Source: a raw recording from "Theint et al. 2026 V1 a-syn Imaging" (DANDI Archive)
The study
Lewy body dementias involve alpha-synuclein aggregates in cortical neurons and impaired visual perception. The authors inject primary visual cortex (V1) of Thy1-jRGECO1a mice with alpha-synuclein pre-formed fibrils, which seed aggregates, or a control solution, and image the awake mice through a cranial window over the following months.

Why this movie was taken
It is one of many recordings of spontaneous and visually evoked activity, not chosen for what it shows. Mouse 342, awake and head-fixed, V1 at 200 µm depth, 4 months after injection; which injection is not stated. Left: two-photon fluorescence of jRGECO1a, a red calcium indicator that brightens when neurons fire; it does not report aggregates. Right: same field, rise above each pixel's 30th percentile (dF/F, 0 to +86%); faint flickering grain is photon noise. Gratings in one of 8 directions were shown to the opposite eye for 1 s, with 3 s of gray screen between; onsets and directions are not in the file. Excerpt of 59.6 s, 150 frames, 0.4 s apart, each averaging 4 raw frames, so fast events are blurred. Frames are aligned; depth motion and bleaching are uncorrected. Pixels 1.1 µm; orientation may be changed.

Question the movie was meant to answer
Which cells in this field change in calcium signal while gratings are shown, when, and how strongly?

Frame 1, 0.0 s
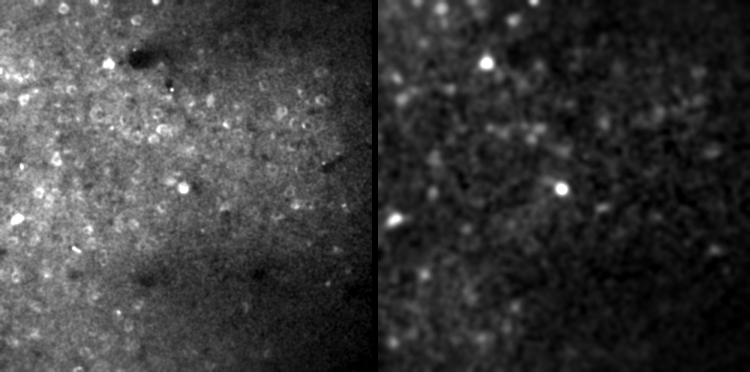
This is layer 2/3 of mouse primary visual cortex, where excitatory pyramidal neurons sit in a dense mesh of dendrites and axons. Thy1 drives jRGECO1a mainly in pyramidal cells. Many somata appear as rings because the indicator is largely kept out of the nucleus, while the haze between them is neuropil. Dark gaps and patches are probably blood vessels, or shadows of vessels nearer the surface.

When a neuron spikes, calcium enters through voltage-gated channels, binds the indicator and brightens the soma; the signal then decays over hundreds of milliseconds as calcium is cleared. In V1 generally, each neuron prefers certain orientations, so a grating should recruit only a subset. The experiment asks which cells respond and how strongly, in cortex that may or may not have been seeded with alpha-synuclein.

Activity is sparse now. Three somata stand far above their own baselines: one near the centre of the field, one beside the largest dark gap and one at the lateral edge nearest the central cell. A few others are modestly raised, and most ringed cells are near baseline. Some small bright spots barely register in dF/F, so they are probably steady fluorescence, perhaps indicator accumulated in lysosomes. Whether a grating is on is unknown, so this firing could be evoked or spontaneous.

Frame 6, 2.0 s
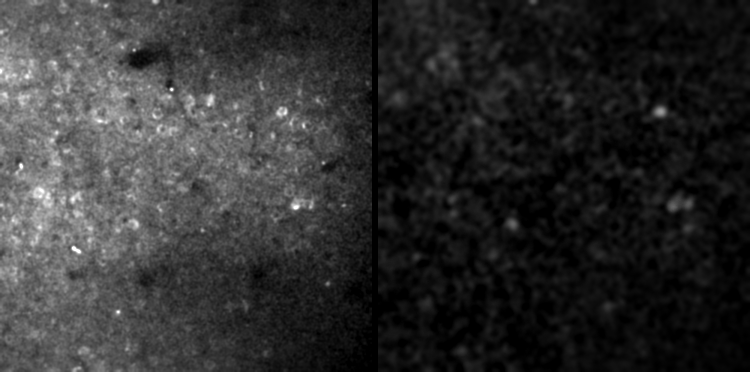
Two of the three neurons that opened the movie fall quiet and clear their calcium, the central one flickers back on, and other cells take brief turns. The soma beside the largest dark gap and the lateral-edge cell fade over about a second, as expected when calcium is extruded and jRGECO1a releases it after a burst. The central soma stays high at 0.4 s, falls by 0.8 s while its immediate neighbour is raised, then rises again at 1.6 s, so it probably fired a second, smaller burst. A soma on the lateral-edge side, farther from the large gap, peaks at 0.4 s and is much dimmer at 0.8 s. A neuron on the opposite side of the field peaks at 1.6 s and is already fading at 2.0 s, when a close pair near it is still modestly raised.

These staggered transients show no shared onset that would mark a grating, so they could be spontaneous or weakly visual. What is shared is the ending: at 2.0 s fluorescence drops by about 6% across the whole field within one 0.4 s step, in somata and neuropil alike. That abrupt, common fall suggests a change in network state or in a shared input; a slight depth shift could contribute.

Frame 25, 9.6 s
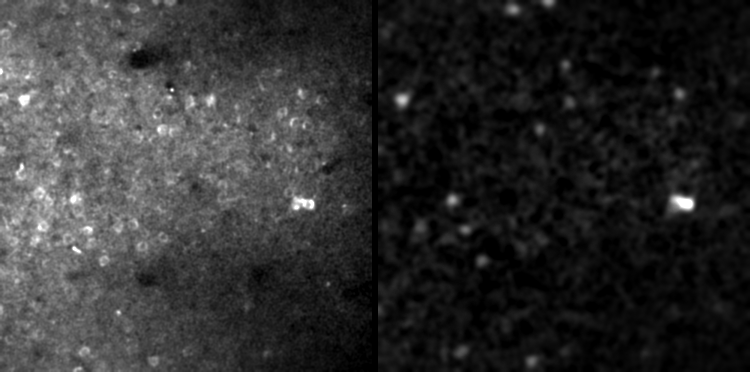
The network recruits a changing minority of neurons, often one or two strong bursts at a time, rather than the whole population. Straight after the 2.0 s drop, a lateral-edge-side neuron fires for a single frame at 2.4 s and one member of the close pair reaches a strong peak at 2.4–2.8 s, before activity thins at 3.2 s. Two more cells, one near the largest dark gap, burst at about 4.0 s. By 5.6 s the neuropil and several scattered somata are raised together, strongest in that same near-gap cell and in the opposite-side neuron that peaked at 1.6 s; with so much neuropil raised, shared synaptic drive is likely. The near-gap cell holds its level at 6.0 s while the opposite-side neuron falls, and both are near baseline at 7.2 s, when another cell dominates. Different cells lead at 7.6 and 8.4 s.

At 9.6 s the close pair fires again and gives the largest response, while neuropil is quiet. Neighbours active together may share input, though bright signal from one could spill into the other.

Fluorescence again drops about 5% across the field in one step at 6.0 s, 4.0 s after the first such drop. That interval equals the grating cycle, so the 5.6 s episode may be tied to it.

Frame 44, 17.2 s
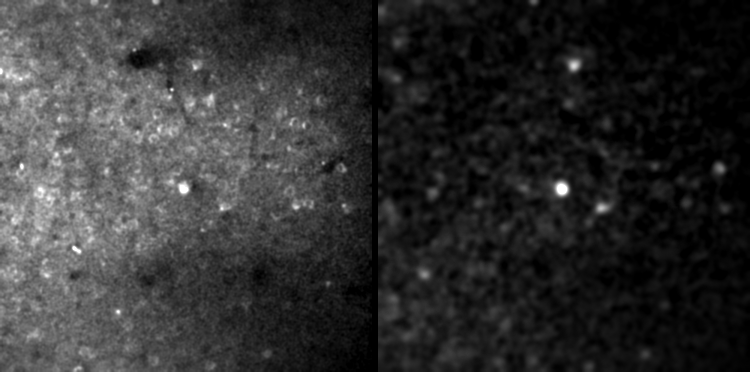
The network keeps passing activity between small, changing sets of neurons, and some of them fire repeatedly. One member of the close pair clears its calcium by 10.8 s, bursts again at 11.2 s as strongly as before, clears, and fires once more at 14.4 s, still modestly raised at 14.8 s. A soma on the lateral-edge side, weakly active at 9.6 s and near baseline at 10.8 s, is strongly raised at 12.0–12.4 s, falls by half or more at 12.8 s and is strongly raised again at 13.6 s, so it fires two separate bursts rather than one prolonged one.

At 16.0 s several neurons clustered in one corner brighten together while neuropil elsewhere is dim, and they have faded by 17.2 s, as shared local input would produce.

The compact central soma that dominated at 0.0 s begins to rise at 16.4–16.8 s and dominates the field at 17.2 s, with weaker responses nearby and beside the gap. It had also risen moderately at 11.2 s, so it is one of the field's recurrent responders.

Whole-field drops of 5–6% come again at 10.0 and 14.0 s. With those at 2.0 and 6.0 s they keep an exact 4.0 s spacing, the grating cycle, so part of the activity is probably stimulus-locked.

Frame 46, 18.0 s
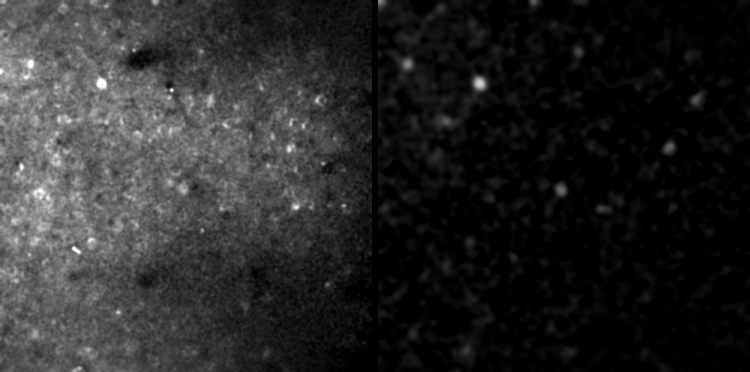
The compact central neuron stops its burst and clears its calcium, while a different neuron near the largest dark gap takes over. The central soma dims stepwise through 17.6 s and is only modestly raised at 18.0 s, consistent with extrusion and buffering plus jRGECO1a's release of calcium, with little or no further firing. The response beside the gap at 17.2 s falls faster and is much weaker by 17.6 s, so it was probably smaller or already decaying.

The newly dominant soma goes from near baseline to strongly raised within one 0.4 s step, the fast-rise, slow-fall asymmetry expected of spiking. Another cell farther out on that side brightens with it, and a few on the opposite side are weakly raised.

Neuropil is broadly raised at 17.6 s, then the whole field loses about 7% of its fluorescence in one step at 18.0 s. This is the next drop in the series spaced 4.0 s apart, so the network is probably following the grating cycle. The new neuron fires against that fall, which makes a selective response, or independent spontaneous firing, more likely than a field-wide rise.

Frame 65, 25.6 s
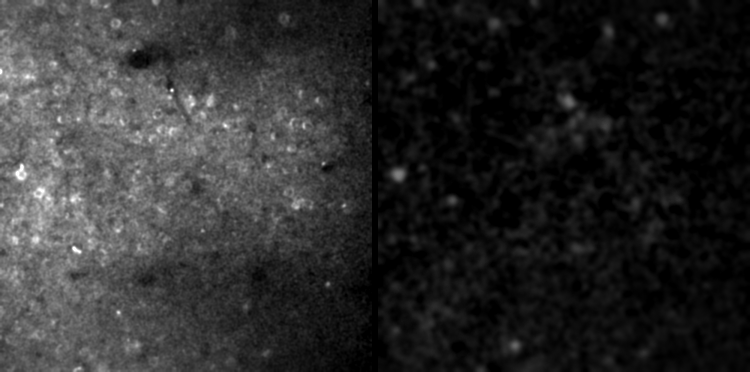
The network swings between near-silence and brief recruitment of small groups. By 19.2 s the dominant soma near the largest gap has lost most of its signal, and scattered somata stand out against dim neuropil; the compact central neuron and its immediate neighbour are modestly raised at 19.2–19.6 s. At 20.8 s a single soma between the gap and the centre fires strongly for two frames while the rest of the field stays quiet.

After a field-wide low at 23.2 s, the central neuron bursts strongly again at 23.6 s, together with two somata farther toward the lateral-edge side and field border. It is nearly silent by 24.0 s. Three closely spaced somata on the lateral-edge side, away from the large gap, are then strongly raised at 24.4 s, with the neuropil around them. Two had been weakly active at 21.6 s. Shared synaptic drive probably made them burst together, and all three are near baseline by 25.6 s.

Another lateral-edge neuron is raised at 21.6 s, near baseline at 23.2 s and raised again at 25.6 s. That spacing matches the 4 s grating cycle, and the whole field also drops by about 6% at 22.0 s, 4.0 s after the previous drop. One cell's single repeat could still be coincidence.

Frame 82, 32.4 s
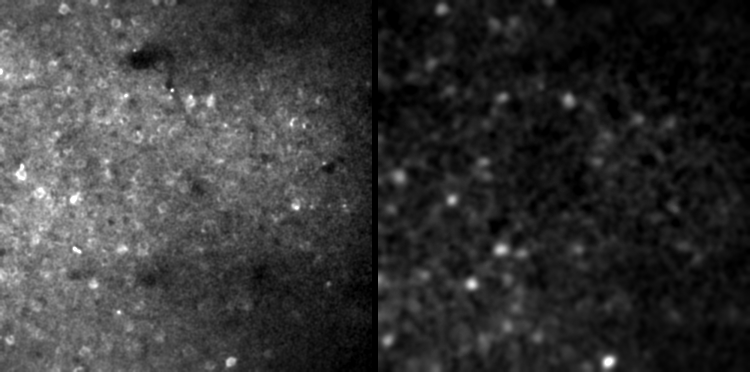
The network alternates between near-silence and brief, selective recruitment, now with sharper contrast. After a low at 26.8 s, the central neuron and its immediate neighbour fire together at 27.6 s, along with the lateral-edge cell that opened the movie. The pair then part ways: the neighbour leads at 28.0 and 28.4 s, and the central neuron takes over at 28.8 and 29.2 s. They therefore share an onset but have different firing histories, probably because common input meets different excitability or inhibition. Several cells on the opposite side join at 28.8 s. By 30.0 s only a weak remnant is left, as calcium is cleared, and at 31.2–31.6 s the field reaches its darkest point so far.

At 32.0 s fluorescence jumps by about a fifth across the field in one step, and many separate somata and the neuropil stay raised at 32.4 s, strongest in a cell at the field's border. Shared synaptic drive, from a grating or brain state, probably contributes.

Three neurons raised at 25.6 s, including the lateral-edge cell, are raised again. The 6.8 s gap does not fit my suggestion that this one cell follows the 4 s cycle, and the field drop that cycle predicts was absent at 26.0 s, though it returned at 30.0 s.

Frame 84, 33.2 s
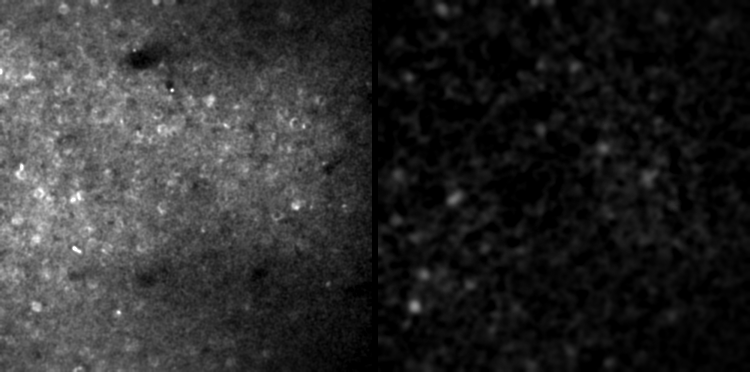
The cells that led the widespread event stop firing and their calcium clears, while a few neurons carry on. The border neuron is strongest at 32.0 and 32.4 s, about half as bright at 32.8 s and near baseline at 33.2 s. That is a normal decline for this indicator: in V1 of other Thy1-jRGECO1a mice the signal halves within 110–180 ms of the last response [PMC6181368], so one 0.4 s step is ample once spiking ends. The field as a whole loses only about 6% over the same 0.8 s, and its fine structure stays similar from frame to frame, so ending activity explains the collapse better than a depth shift.

Individual cells follow their own courses. A lateral-edge-side neuron, already active, brightens slightly at 32.8 s and remains modestly raised at 33.2 s, suggesting continued firing. A central soma and adjacent neuropil rise at 32.8 s and largely fade by 33.2 s, probably a brief local burst. Different nearby lateral-edge somata stand out in each frame, which fits sequential firing within a local group.

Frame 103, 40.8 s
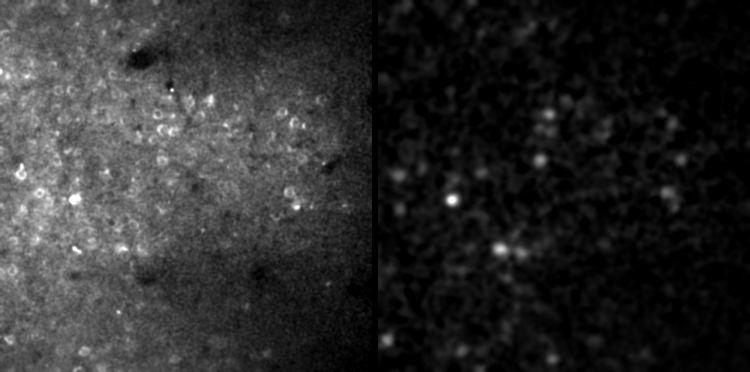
The network again hands activity between small sets of neurons, with near-silence at 38.4 s. During a weak, diffuse rise at 34.4–34.8 s, one member of the close pair is clearly raised; scattered somata then stand out from dim neuropil at 35.6 s. They are largely replaced by 36.4–36.8 s, when an opposite-side neuron and one near the largest gap fire strongly.

At 39.6 s a central neuron near that gap gives the strongest response, with neighbours and neuropil raised, suggesting a strong burst amid shared local drive. It has lost most of its signal by 40.0 s, while an immediate neighbour builds to its own peak at 40.4 s and is fading at 40.8 s. A lateral-edge-side soma then takes over at 40.8 s, beside a separate pair that had peaked at 40.0 s. One of that pair was weakly active at 35.6 s.

Some cells now repeat what they did 32 s earlier. The close pair's member was active at 2.4–3.2 s and again at 34.4–35.2 s, and an opposite-side soma at 6.4–6.8 s and again at 38.4–38.8 s. Eight directions at 4 s each take 32 s, so these are probably direction-tuned responses to gratings shown in a fixed order. The field drop skips 34.0 s but returns at 38.0 s.

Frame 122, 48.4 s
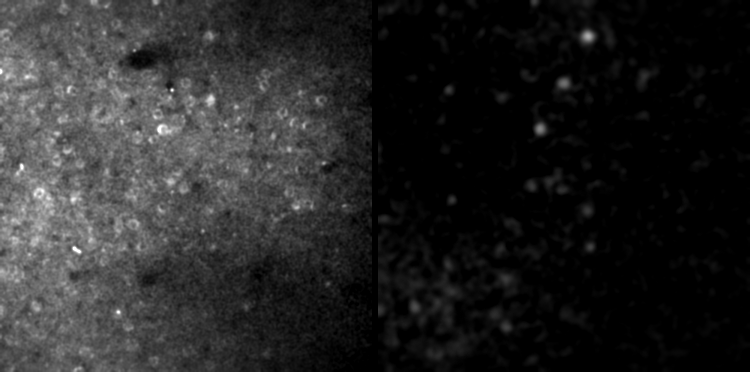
The network cycles through two more rounds of quiet and selective recruitment. The strongest soma and the pair active at 40.8 s are near baseline by 42.0 s, ample time for calcium clearance. At 42.8 s a lateral-edge-side neuron fires alone for one frame, and at 43.2 s scattered somata rise, led by one near the largest gap.

At 43.6 s the central neuron bursts strongly and holds at 44.0 s, joined at first by the soma beside the largest gap. These are two of the three cells that opened the movie, so the partnership may reflect shared tuning or input. By 44.8 s neuropil is raised across the field and different somata dominate, suggesting broad synaptic drive. The field is almost silent at 46.0 s and still quiet at 47.2 s.

A single cell between the large gap and the centre fires strongly at 48.0 s. At 48.4 s it is fading, and two other neurons in that region stand out moderately, while one corner shows a weaker, diffuse rise.

Fluorescence drops by nearly 8% in one step at both 42.0 and 46.0 s, exactly on the 4.0 s series, so the rhythm of this activity is locked to the grating cycle. Brain movement in step with the gratings could add to the drops, but it would not explain which cells fire.

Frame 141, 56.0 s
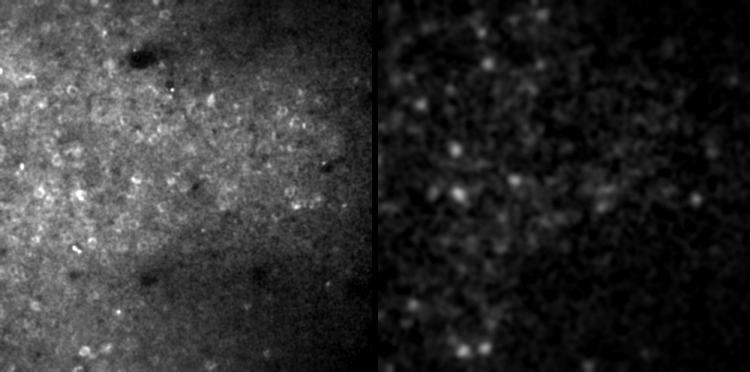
V1 goes through two more rounds of selective recruitment and quiet. At 49.6 s, a soma level with the largest gap and one in the corner that was diffusely raised at 48.4 s fire strongly. By 50.8 s both are near baseline, consistent with calcium clearance. At 51.2–51.6 s the central pair rises together, 32 s after it did so at 19.2–19.6 s, one full set of eight directions, and an opposite-side neuron joins at 51.6 s. The corner neuron is raised again at 52.0 s.

The central neuron then fires a sustained burst from 52.4 to 53.2 s, the strongest signal in the field at its start. At 53.2–53.6 s a close neighbour of the corner neuron and two other widely separated cells reach equally strong responses, while neuropil stays fairly quiet, suggesting bursts in selected cells rather than a general rise.

After another lull at 54.8 s, the corner neuron fires at 55.6 s. At 56.0 s one of the 53.6 s cells brightens again, now with its immediate neighbour, and more neuropil and many moderate somata rise too, perhaps through shared drive.

Abrupt field drops of about 6% at 50.0 and 54.0 s keep the exact 4.0 s spacing, with changing cells active in each cycle.

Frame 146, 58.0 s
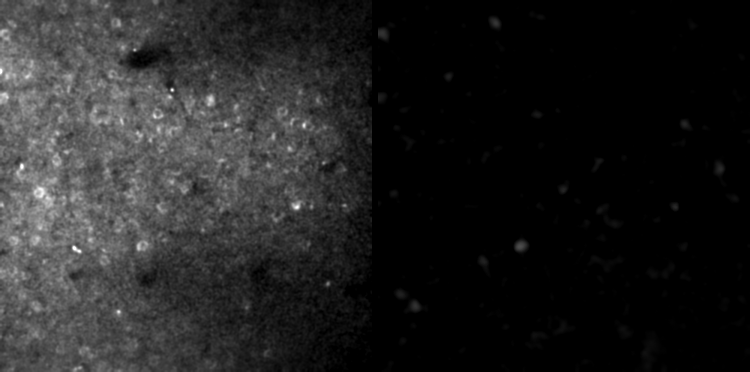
V1 lets the 56.0 s group fall quiet, then recruits a new set. The corner neighbours lose about half of their signal by 56.4 s and are only weakly raised at 56.8 s, as expected when calcium is cleared after a burst. Two other neighbouring somata rise briefly at 56.8 s, and activity stays modest at 57.2 s.

At 57.6 s a soma near a smaller dark patch, on the far side of the centre from the largest gap, jumps from near baseline to the strongest response, probably a burst. Several distant cells and some neuropil rise too, suggesting shared drive.

By 58.0 s almost the whole field drops below baseline, losing about 11% in one 0.4 s step. jRGECO1a is fast enough for much of this, since its signal halves within 110–180 ms in V1 of Thy1-jRGECO1a mice [PMC6181368], although a small depth shift could add to it. The leading soma keeps its ring and remains weakly raised. The drop comes exactly 4.0 s after the one at 54.0 s, the largest of a series locked to the grating cycle, so an event in each stimulus cycle probably quiets the field.

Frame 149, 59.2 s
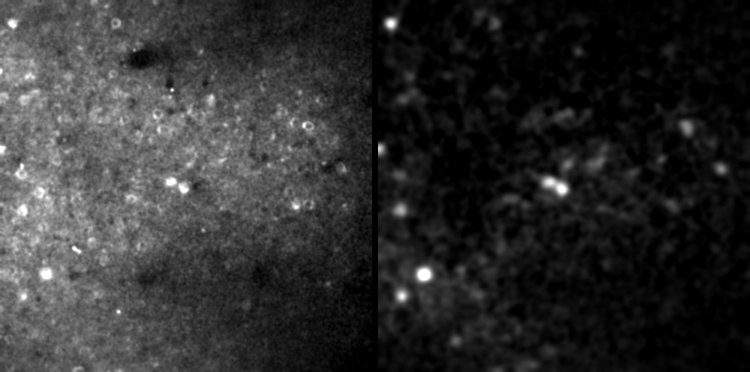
V1 finishes its quiet phase, then abruptly recruits a sparse but strong new set of neurons. The leader of the 57.6 s event is only weakly raised at 58.4 s and near baseline by 58.8 s, as expected once firing slows and calcium is cleared. The lull lasts through 58.8 s, broken mainly by one modestly raised soma on the opposite side, which is no longer prominent at 59.2 s.

At 59.2 s, the adjacent central pair and several somata on the lateral-edge side jump from near baseline within 0.4 s, with neuropil modestly raised. Shared synaptic drive probably triggered bursts in selected cells. Their rises are far too large and selective for a focus shift, and the steady bright spots persist.

The same central pair burst together at 27.6 s, close to 32 s earlier, which is one full set of eight grating directions. The lateral-edge partners differ, so part of this event may be a repeatable, direction-tuned response and part spontaneous. Rises at 56.0, 57.6 and 59.2 s are closer together than 4 s, but they fall within a cycle whose shared drop came at 58.0 s, so they do not weaken the stimulus-locked rhythm.

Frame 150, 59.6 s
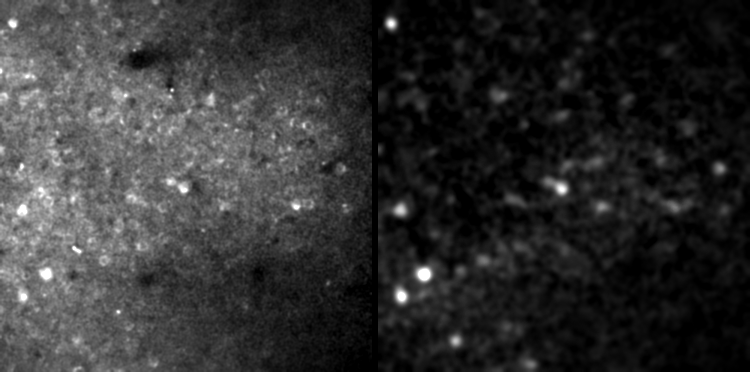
V1 sustains the new activity rather than letting it collapse, but its members now diverge. In the adjacent central pair, one neuron loses about half of its signal within 0.4 s while its partner barely dims, so the partner probably fired longer or more strongly. The two cells evidently burst together without sharing the same time course. On the lateral-edge side, the strongest soma stays at the top of the display range, two others brighten further and another rises from weak to clear. Continued spiking there probably outpaces calcium clearance. A central neuron near the pair also rises modestly.

A soma at the field's border falls to about a third of its level, a decline that calcium clearance alone can produce in 0.4 s. Neighbouring cells changing in opposite directions argue for separate firing rather than a common focus shift.

The movie ends mid-event. Brief, selective recruitment of changing neurons continues to the last frame; the drops every 4.0 s and the repeats after 32 s tie part of it to the gratings, but this final burst cannot be assigned to a particular direction.

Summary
Layer 2/3 of V1 passes activity among small, changing groups of pyramidal neurons, on a rhythm set by the grating cycle. Spiking lets calcium in and brightens jRGECO1a quickly; most strong somata lose about half their signal within 0.4 s. Three neurons dominate at 0.0 s. A broader rise at 5.6 s includes neuropil, suggesting shared synaptic drive. One central neuron bursts strongly at 0.0, 17.2, 23.6, 28.8, 43.6, 52.4–53.2 and 59.2–59.6 s; three close neighbours fire at 24.4 s, the central pair at 27.6 s, and many cells at 32.0–32.4 s after the darkest point of the movie. At 59.2 s the central pair and lateral-edge cells fire, and several still hold or gain signal at 59.6 s. Fluorescence across the field drops by 4–11% in a single frame at 2.0 s and every 4.0 s after it, in 13 of 15 cycles (not at 26.0 or 34.0 s). The field dims about 5% overall, probably partly by bleaching; no other clear trend in activity is evident.

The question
The movie answers this better than single frames suggest. Strong responders include the central neuron and its neighbour, the close pair, the corner neighbours and the lateral-edge group; their peaks approach or reach the +86% display limit, so true peaks may be higher. Activity is locked to the 4.0 s stimulus cycle: some cells repeatedly fire at one point in it, the central neuron mostly just before and after its end. The same rhythm appears in three other grating recordings compared and not in one recorded in front of a black screen. In the 2 s after each field drop, but not in the 2 s before it, the pattern of active cells also repeats after 32 s, the time for eight directions in fixed order. Examples are one of the close pair (2.4–3.2 and 34.4–35.2 s), an opposite-side soma (6.4–6.8 and 38.4–38.8 s) and the central pair (19.2–19.6 and 51.2–51.6 s). This suggests direction-tuned responses and a grating onset near the drop. Exact onsets and directions remain unknown, each direction appears about twice, and movement locked to the stimulus may add to the drops. The movie says nothing about which injection was given.

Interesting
1. The whole field dims abruptly once per stimulus cycle, close to when the repeatable responses start. Suppression or withdrawal of drive at grating onset, a change in arousal, or a small cycle-locked brain movement could cause it. I am confident of the 4.0 s timing, not of the cause. Stray screen light is unlikely as the main cause, because bright tissue loses more signal than a vessel shadow. Test: stimulus times, pupil and running records, and a second, calcium-insensitive label.

2. Central neighbours start bursts together at 27.6 and 59.2 s but then diverge, the lead passing from one to the other. They may share input yet differ in excitability or inhibition. The divergence is clear, its cause a guess. Test: unaveraged frames with neuropil subtraction, then paired recordings.

3. Small bright spots persist through lulls and bursts, the brightest varying by only a few percent, so they are probably not reporting spikes. jRGECO1a is known to accumulate in lysosomes [PMC4846379]; lipofuscin is another candidate, and nothing here identifies them as alpha-synuclein. I am confident of their steadiness, not their identity. Test: spectral imaging, indicator-free littermates, and staining for LAMP1 and phosphorylated alpha-synuclein.

